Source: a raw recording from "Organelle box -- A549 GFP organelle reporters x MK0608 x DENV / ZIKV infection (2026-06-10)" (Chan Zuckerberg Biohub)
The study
Live A549 human lung adenocarcinoma cells carry one GFP organelle marker and one mCherry virus reporter. Wells are uninfected or infected with the virus matching the reporter, with MK-0608 (an inhibitor of viral genome replication) or its solvent DMSO.

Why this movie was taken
It is one of 16 fields of well C2, dengue virus with DMSO, the infected arm without antiviral; companion wells are uninfected and/or given 30 uM MK-0608. It was not chosen for what it shows. Top left: GFP-TOMM20 (mitochondrial outer membrane), maximum projection that may not span the cells' whole depth. Top right: label-free phase, one plane. Bottom left: mCherry pAL40, the dengue sensor; from general knowledge, such sensors are anchored in the endoplasmic reticulum and move to the nucleus once the viral protease cuts them. Bottom right: merge, GFP green, mCherry magenta. Spinning-disk confocal, 0.352 µm per pixel. Four frames, at 0, 6, 12 and 18 h; filming began a few hours after virus was added, dose not given. Cells can move, divide or detach unseen between frames. Fixed contrast, gamma 0.7; bright parts can saturate; no bleaching, drift or focus correction.

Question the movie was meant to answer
Do the sensor's distribution, the mitochondria and the cells change over 18 h of dengue infection without antiviral, and if so when and in which cells?

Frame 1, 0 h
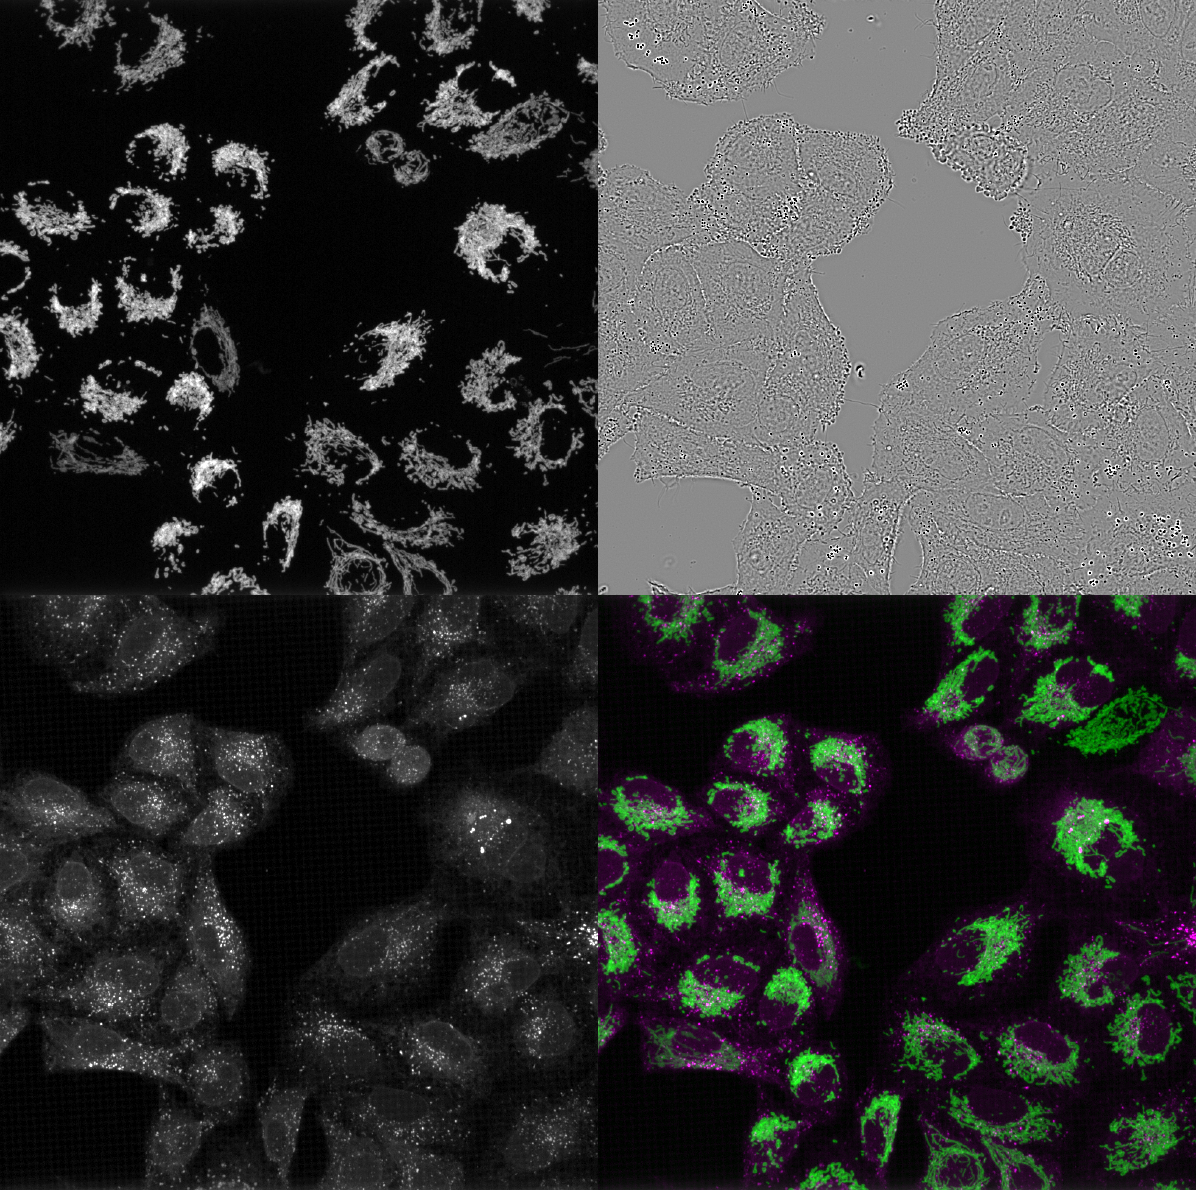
These A549 lung epithelial cells carry two reporters: GFP-TOMM20 marks the outer membrane of their mitochondria, and pAL40 should report dengue protease activity. Dengue enters by endocytosis and translates its RNA into a polyprotein at the endoplasmic reticulum, where the viral NS2B-NS3 protease cuts it. In sensors of this type the same protease frees mCherry from its ER anchor, so it collects in the nucleus. With only DMSO present, replication is unblocked, and the movie asks which cells reach that stage and whether their mitochondria or survival change.

At this point, a few hours after virus was added, no cell shows clear nuclear accumulation. The sensor is spread through the cytoplasm, and nuclei are at most about as bright as their surroundings, consistent with little cleavage yet, though uninfected cells would look the same. The many cytoplasmic puncta are probably sensor aggregates or lysosomal mCherry, not evidence of infection. Mitochondria form dense tubular networks, usually gathered on one side of the nucleus; a few cells have dimmer TOMM20 and longer filaments, probably reflecting variable reporter expression. The cells are flat and spread in patches around open substrate. One small, rounded, touching pair resembles daughters of a recent division, so some cells are probably still cycling.

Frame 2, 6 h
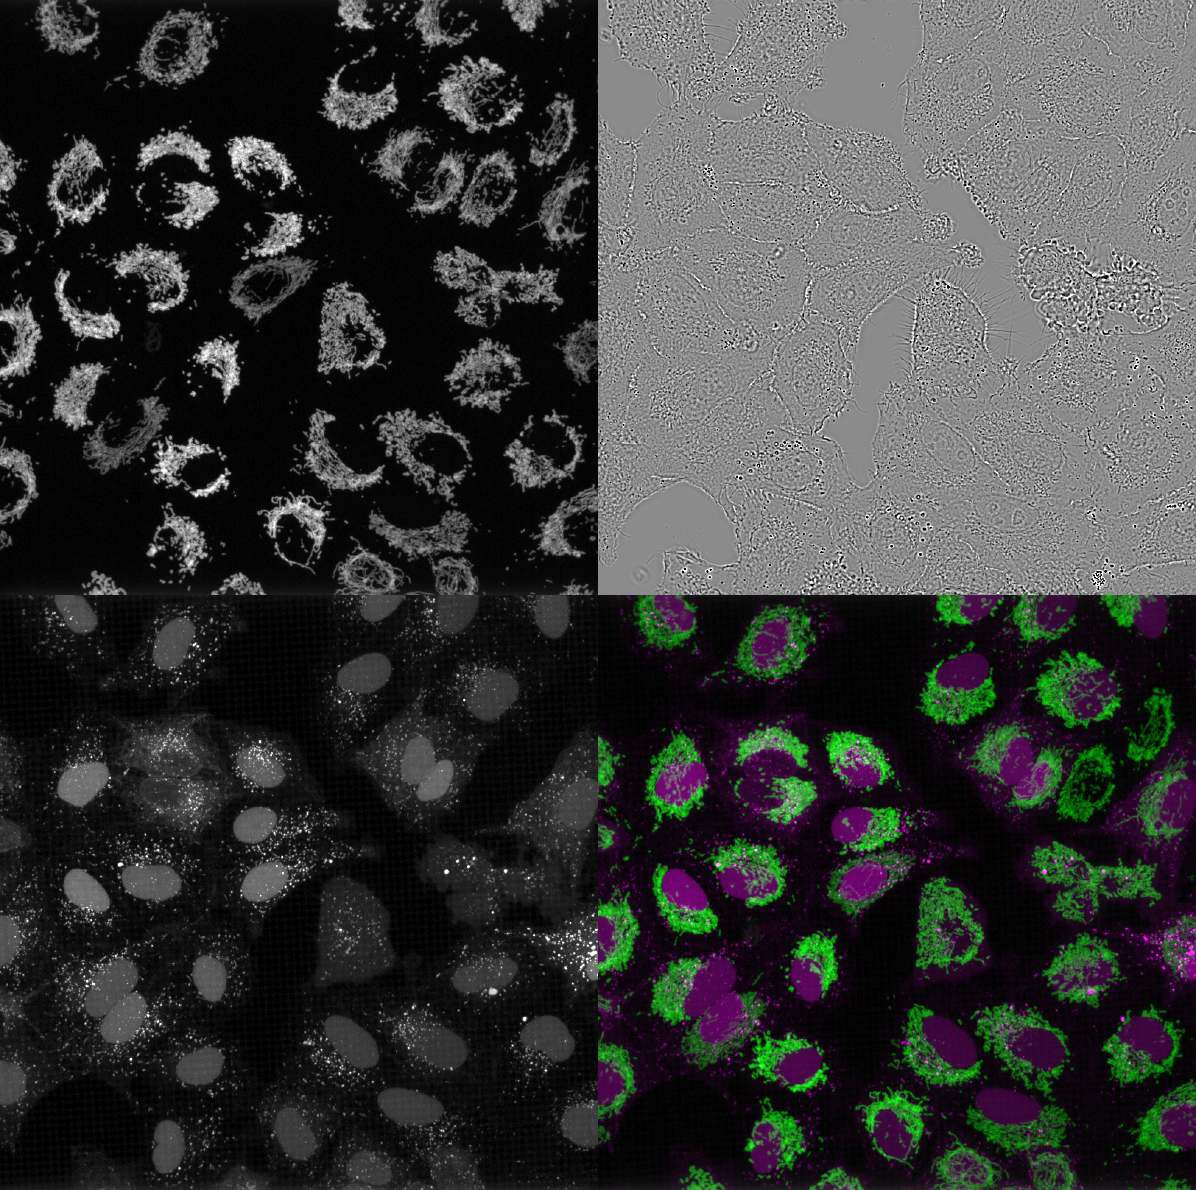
Dengue protease is now active in most of these cells. Between 0 and 6 h, pAL40 mCherry left a diffuse cytoplasmic pool and concentrated in nuclei, as expected when NS2B-NS3 cuts the sensor's ER anchor. Three uninfected companion fields show no such shift at the same age, so widespread first-round infection is the likely cause; a similar reporter began moving about 8 h after infection in other work [PMC9640912]. The puncta persist, probably because that mCherry is aggregated or lysosomal.

The touching pair from 0 h has probably flattened into two neighbours with the same dim TOMM20, now with sensor-positive nuclei, so recent daughters switch too. Another adjacent pair keeps a mainly cytoplasmic sensor and may be uninfected or lagging. One cell that already lacked mCherry at 0 h is now two, probably by division; without sensor, their infection cannot be read. A lone cell with diffuse sensor and retraction fibres could lack cleavage or be near mitosis.

Mitochondria remain tubular around sensor-positive nuclei, so protease activity precedes any obvious mitochondrial collapse. One large cell has thickened, with a blebbing edge, dispersed sensor and mitochondria in three masses; it is probably dividing, perhaps abnormally, though stress is possible. Most cells stay flat and have narrowed the open gap, showing little cell death so far.

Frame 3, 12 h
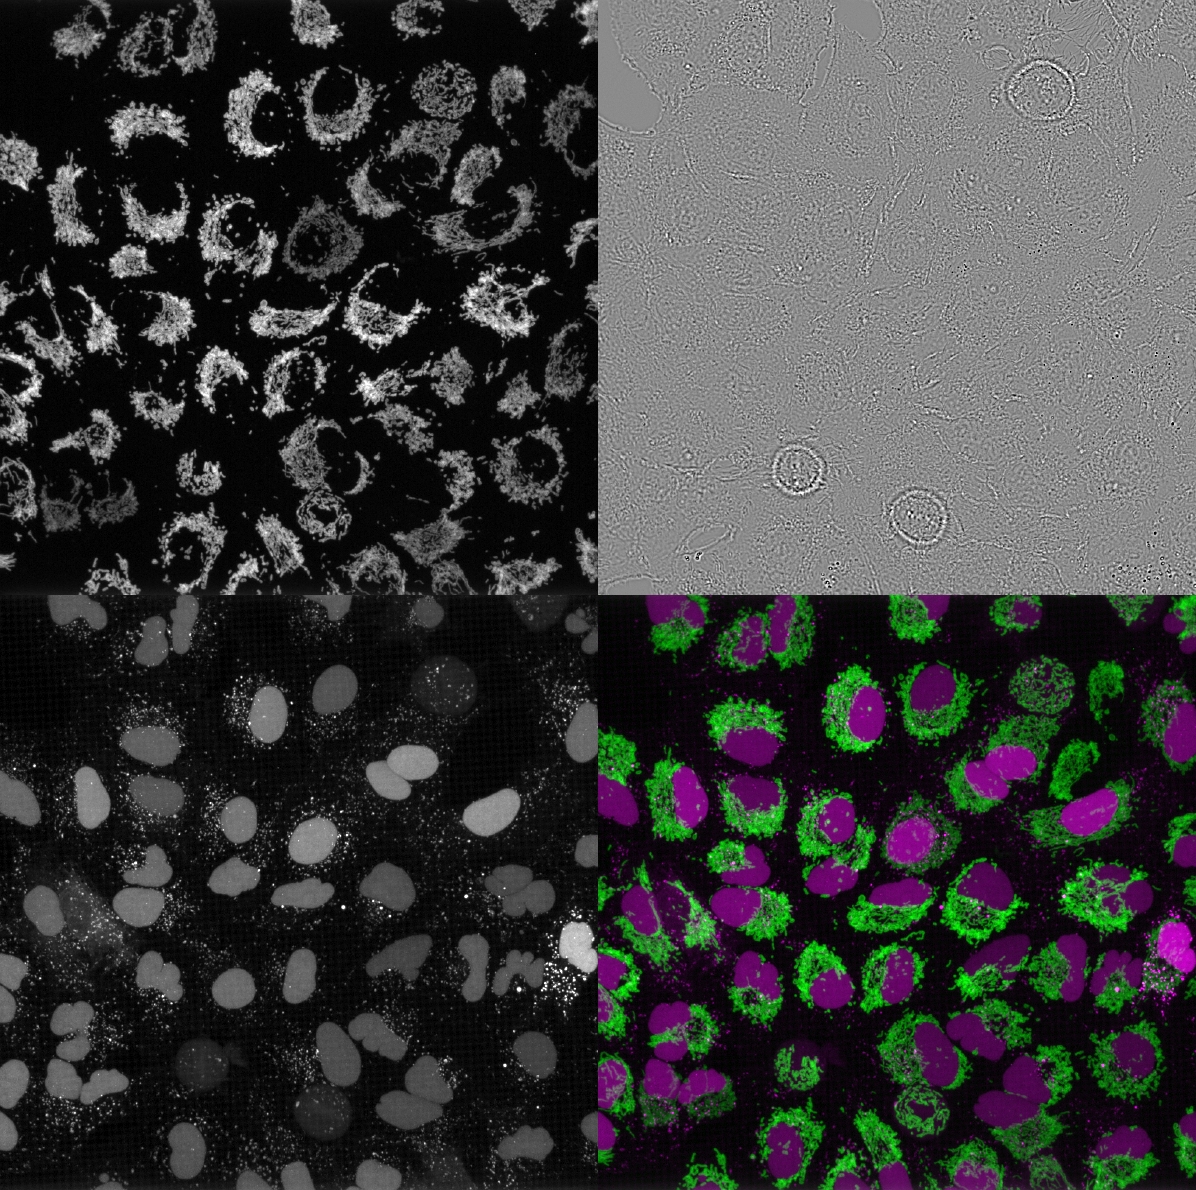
Cleavage has continued, and nearly every flat cell that expresses the sensor now holds pAL40 mCherry in its nucleus. Typical nuclei are about half again as bright as at 6 h and the cytoplasmic haze is weaker. The pair that lagged at 6 h has switched too, with two moderately bright nuclei in the same place; one cell still keeps much diffuse sensor, and two neighbours with normal mitochondria still show almost none.

Three cells have rounded, with smooth margins and faint, dispersed mCherry. They are probably mitotic, because nuclear-envelope breakdown would release the freed reporter; early death is less likely. Where the thickened, three-lobed cell stood at 6 h, a flat cell or pair now carries closely packed lobed nuclei and tubular mitochondria, which favours division over a dying cell. More nuclei fill the field and the gaps have almost closed, so division, migration or both continue.

About a quarter of nuclei are kidney-shaped or lobed, more than at 6 h, often with mitochondria in the indentation. Some mitochondria ring a clear juxtanuclear area, perhaps the Golgi or a viral replication compartment. Crowding or recent mitosis could also indent nuclei, and uninfected companion cells include lobed nuclei beside compact mitochondria. The mitochondria stay tubular, without general collapse.

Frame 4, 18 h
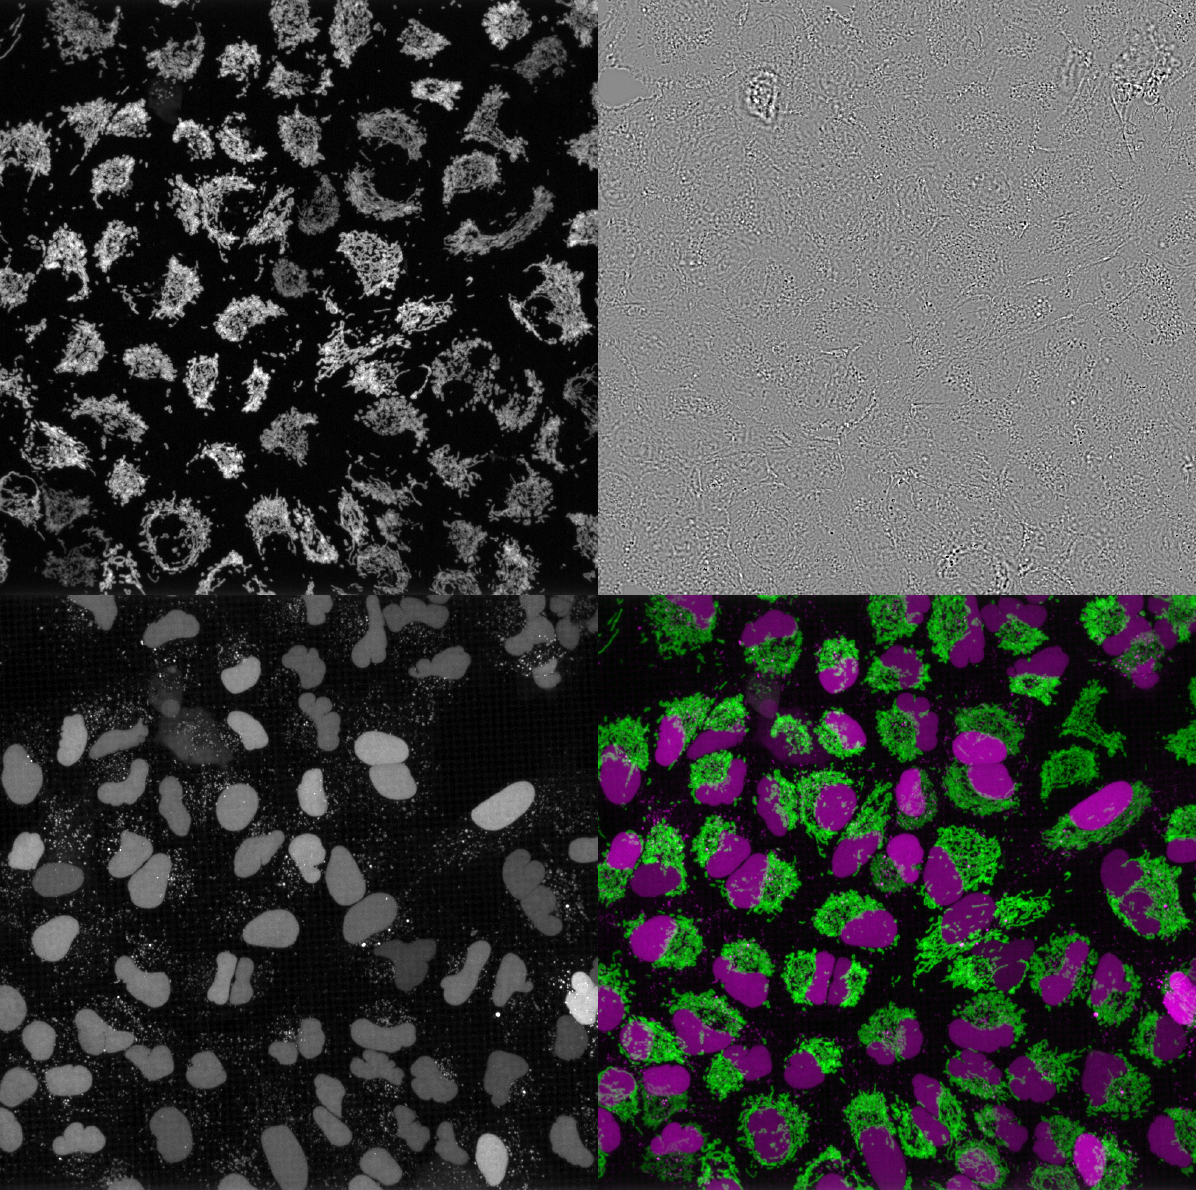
By 18 h the layer is still growing despite widespread protease reporting. pAL40 mCherry stays nuclear in most cells, but typical nuclei are only slightly brighter than at 12 h, and smaller on average. New freed reporter therefore probably little more than keeps pace with division. Nuclei are more numerous, and the three smooth, rounded cells are gone. A touching pair of sensor-positive nuclei lies near where one of them stood, as expected if reporter re-enters daughter nuclei. Another pair, with mirrored mitochondrial masses, lies where a flat cell with one nucleus had been, so it probably divided within the interval.

A few cells differ. One keeps a diffuse sensor; beside it a shrunken, irregular body with dim TOMM20 is probably dying or detaching. The two neighbours with almost no mCherry persist with normal mitochondria; they probably lack the sensor, so they could be infected unseen.

Nearly half the nuclei are now indented, often around compact mitochondria, some ringing a clear centre. Uninfected companion fields also show lobed nuclei and compact mitochondria when crowded, so viral compartments are not required. The networks remain tubular. In uninfected fields the sensor is still cytoplasmic at 18 h, so its relocation depends on infection. In one dengue field with MK-0608 it came later, mainly by 12 to 18 h, so the inhibitor appears to delay cleavage rather than abolish it.

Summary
These A549 cells report dengue NS2B-NS3 protease activity: cleavage should free pAL40 mCherry from its ER anchor so it collects in the nucleus. At 0 h, the sensor was cytoplasmic and punctate with no clear nuclear excess. By 6 h, most sensor-expressing cells had concentrated it in their nuclei, consistent with viral polyprotein being made and processed in many cells within one interval. By 12 h nearly all had done so and typical nuclei were about half again as bright; they brightened little more by 18 h. Two cells showed almost no sensor and cannot be scored. Cells kept dividing: a pair of probable daughters at 0 h was sensor-positive by 6 h, three cells rounded at 12 h, and a mirrored pair appeared at 18 h. Nuclei became much more numerous and closed most of the open space. Many became indented beside compact mitochondria. TOMM20 networks stayed tubular, and only one shrunken body at 18 h looked clearly like a dying cell. Protease reporting therefore preceded any general mitochondrial or cellular collapse.

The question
The movie answers much of it. The sensor's distribution clearly changes: the main switch falls between 0 and 6 h, in most expressing cells, and most laggards convert by 12 h. Three uninfected companion fields, with or without MK-0608, kept a cytoplasmic sensor through 18 h, so the switch depends on infection. In one dengue field with MK-0608 it was rare at 6 h, mixed at 12 h and widespread by 18 h, which suggests delay rather than a block. Mitochondria become more compact as cells crowd, but uninfected mitochondria do too, and no general fragmentation or TOMM20 loss is visible; in other A549 work dengue impaired mitochondrial fusion by 24 h [PMC4696832], which still images of TOMM20 might miss. Cells mostly survive and become crowded. Six-hour gaps hide individual switching times, divisions and lost cells, and TOMM20 does not report mitochondrial function.

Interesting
1. Indented nuclei: notched or lobed nuclei rise from about one in seven at 6 h to nearly half at 18 h, some around a mitochondria-free centre. Viral replication compartments could press on them, but uninfected cells also have lobed nuclei and a sparser dengue field showed fewer, so crowding or recent mitosis may suffice. The rise is clear; its cause is uncertain. Stain NS3, double-stranded RNA, Golgi and lamin, and compare density-matched uninfected cells.

2. Fading puncta: the summed mCherry puncta signal fell about 40% between 12 and 18 h although cells multiplied. It fell by about a third in a second dengue field and the MK-0608 dengue field, but by 6% or less in three uninfected fields, so bleaching alone is unlikely. Cleavage may drain the pool that refills the puncta while turnover removes them. I am fairly sure of the decline, not of the mechanism. Test with a cleavage-resistant sensor and a lysosomal marker.

3. Division after switching: rounded cells at 12 h and the mirrored, sensor-positive pair at 18 h suggest protease-positive cells still divide, which would spread viral compartments to daughters. One thickened cell with three mitochondrial masses at 6 h was followed by closely packed lobed nuclei, perhaps an abnormal division. This is probable, but no division was followed. Image every 10 minutes with a DNA dye, then stain for viral RNA.

